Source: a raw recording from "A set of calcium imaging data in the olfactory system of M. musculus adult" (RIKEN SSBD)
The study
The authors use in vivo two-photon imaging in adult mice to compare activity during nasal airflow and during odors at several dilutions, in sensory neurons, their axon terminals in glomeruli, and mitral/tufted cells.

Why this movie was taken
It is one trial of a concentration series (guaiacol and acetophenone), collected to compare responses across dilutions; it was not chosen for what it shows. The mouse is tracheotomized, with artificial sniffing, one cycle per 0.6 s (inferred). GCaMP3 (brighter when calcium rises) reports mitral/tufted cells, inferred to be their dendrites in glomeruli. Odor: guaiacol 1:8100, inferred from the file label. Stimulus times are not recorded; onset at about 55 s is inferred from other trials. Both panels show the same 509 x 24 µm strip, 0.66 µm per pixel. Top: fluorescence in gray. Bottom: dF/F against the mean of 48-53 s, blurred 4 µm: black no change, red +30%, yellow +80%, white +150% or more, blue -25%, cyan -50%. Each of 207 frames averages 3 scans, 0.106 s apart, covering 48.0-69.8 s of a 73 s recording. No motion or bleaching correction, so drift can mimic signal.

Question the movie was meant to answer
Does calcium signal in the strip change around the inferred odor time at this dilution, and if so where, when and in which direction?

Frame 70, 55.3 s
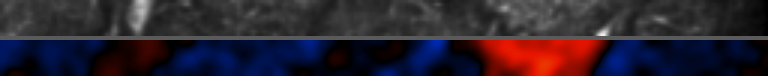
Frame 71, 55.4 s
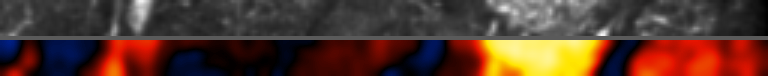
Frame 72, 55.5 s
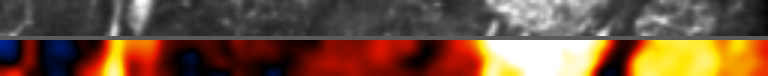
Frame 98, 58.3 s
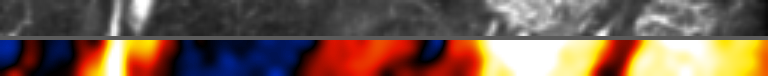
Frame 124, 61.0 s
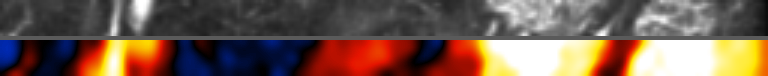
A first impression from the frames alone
The glomerulus that starts later adapts less and outlasts the earlier one. Seen: the first glomerulus jumps at 55.3 s while the second is still at or below baseline. The second follows at 55.4 s and repeats the first's climb about one frame later. The order reverses at the end: at 61.7-62.2 s the first has mostly collapsed while the second keeps a clear core. Measured in the notes: sniff peaks fall about 30% in the first and about 6% in the second, and companion trials at 1:2700 and 1:900 repeat the contrast in adaptation. Established: lower odor sensitivity alone would predict a later start and an earlier end. Inference: the two receptor channels differ in adaptation or in presynaptic inhibition as well as in threshold, so at this dilution one signals onset and the other signals continued presence.

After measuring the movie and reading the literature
Late-starting glomerulus fades less and outlasts its neighbor
In one mouse smelling weak guaiacol, one smell-processing unit switched on slightly later than its neighbor yet faded less and stayed on longer at three of the four strengths tested, while at the strongest it started together with its neighbor, faded more, and then stayed active for at least eight seconds after the odor apparently ended.

What could not be tested comes first: odor at the nose, thresholds at lower dilutions, repeats at one dilution, and axon terminals. Everything is from one mouse, with one trial per condition.

Two neighboring glomeruli, seen through the dendrites of their output neurons, answered weak guaiacol differently. B started just under one frame after A at 1:8100, without overlap among 54 patches, adapted less (6% against 29%), and responded more strongly to the sniff after the last full one (79% of its late peak against 53%). The whole pattern appears in 3 of 5 movies. At 1:100 the lag is absent and the adaptation contrast reverses; with acetophenone B ends first. Motion, clipping and shared-frame averaging do not explain it.

B outlasts A in 4 of 4 guaiacol trials, by an amount that grows with dose, and not in the acetophenone trial. At 1:8100 and 1:2700 both then decay equally fast. I infer, at about even odds, that residual guaiacol still drives a more sensitive receptor in B. Later onset would then not mean lower sensitivity. Evidence against: B already oscillates with airflow, and its 1:900 tail oscillates hardly more (0.097 against 0.077); its decay at 1:900 is slower; its first sniff is small. Nor is B a delayed copy of A, since its steady oscillation leads by 0.04-0.09 s.

The adaptation contrast, present in 4 of 5 trials, is partly exposed to indicator saturation. A ceiling for B only 4-9% above its peak would equalize the decline in the three trials with the full pattern. Against this, equally close ceilings leave A declining more in those three, and acetophenone, where B is far from its plateau, keeps the contrast. The reverse contrast at 1:100, with rebound, shows that weak adaptation is not a fixed property of B. The proposed division into an onset channel and a presence channel is not supported. Receptor, presynaptic and circuit causes remain untested.

The nearest paper opened, on glutamate signals at mitral/tufted dendrites, already reports glomerulus-specific latency, adaptation and slow return, with dose-dependent adaptation (PMC8059884). What is left is the particular pairing and the single-trial rebound. The likely source paper (Iwata 2017) could not be read; the file label suggests that it may plot these trials. I rate this a new case of a known kind. The 1:100 suppression and rebound deserves repeats first.

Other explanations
1. Indicator compression hides adaptation in B (25% as a partial cause, 10% as the whole). For: B is near a plateau. In a GCaMP Hill inversion (n=2.1, assumed), a B ceiling only 4-9% above its early peak would make B's decline equal A's (A taken at 1.5x its ceiling) in the three trials with the effect. The model does not exclude this. Against: with equally close ceilings (5% above each region's maximum over all trials) A still declines more in those three: 47/18, 67/25, 66/42%. In acetophenone, at B's ceiling from the guaiacol trials, the contrast remains (42/12%).

2. Slow receptor or sensory-neuron kinetics in B (30%). For: long response at 1:100, slower decay at 1:900. Against: fast decay at 1:8100 and 1:2700. Not excluded.

3. Circuit origin: presynaptic, lateral or feed-forward inhibition (25%, may coexist). For: fall and recovery of B at 1:100. Against: nothing direct; sensory-neuron depression or depolarization block would look the same.

4. B simply less sensitive (below 10%): predicts a later start and an earlier end; against it, 4 of 4 guaiacol trials.

5. Motion, clipping, scan timing, bleed-through (below 3%). Checks.

These overlap; percentages are not exclusive.

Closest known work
PMC8059884 (Moran 2021; opened, passages): nearest. Glutamate onto mitral/tufted dendrites, artificial inhalation: glomeruli differ for one odor in onset latency, duration, adaptation and slow return after offset; in many glomerulus-odor pairs higher concentration turned sustained responses into highly adapting ones; calcium and glutamate patterns correlate at r = 0.87-0.90. Same: each component seen here. Left as new: only the pairing in neighboring glomeruli (later start with weaker adaptation and longer response, 3 of 5 trials), and B's fall and rebound at 1:100 (1 trial), neither found in the passages read.

PMC6397951 (opened, passages): onset latency is set by the glomerulus, spread about 150 ms; persistent glomeruli mapped. Juxtaglomerular cells, no dilution series.

PMC11908152 (opened, passages): more sensitive mitral/tufted glomeruli are often non-monotonic in concentration; not rapid adaptation, unlike B's progressive fall.

PMC8474650 (opened, passages): output adapts more than input to repeated odor; 28 of 500 output measurements show both on and off responses.

PMC13066794 (opened, passages): long odor-specific post-odor activity, inverted, whereas B's is positive.

PMC7073388 (opened, passages): homologous glomeruli match in latency and decay but differ in respiration-locked fluctuation.

PMC4585128 (opened, passages): habituation after 30 s odor mostly peripheral.

PMC6674558 (Spors 2006) and PMC6666444 (Lecoq 2009): not in the open collection; leads only.

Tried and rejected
Clipping, motion and mixed sub-regions: rejected as causes. Slow calcium clearance in B: against it at 1:8100 and 1:2700, not tested cleanly at 1:900 or 1:100. Indicator compression: not excluded, because a B ceiling 4-9% above its peak would suffice. My earlier statement that A adapts at least twice as much under equal ceilings was wrong for 1:900 (about 1.5 times) and is withdrawn. Sniff locking of the 1:900 tail as proof of odor drive: withdrawn, since airflow alone gives nearly that amplitude. Onset shift between trials: mostly sniff timing. The 0.48 s acetophenone lag at a fixed threshold reflects B's small first sniff; on own-maximum scale it is 0.023 s. Movie 23 was not in the list.

Processing: both regions share every frame, so averaging 3 scans blurs a lag but cannot reverse it; 0.07-0.09 s is below one 0.106 s frame and comes from interpolation. Fractional declines use the gray panel, so color saturation of the dF/F panel is irrelevant. The 48-69.8 s excerpt truncates B's tail at 1:100. Missing bleaching correction leaves B drifting to about -0.13 late, which would shorten, not lengthen, its tail.

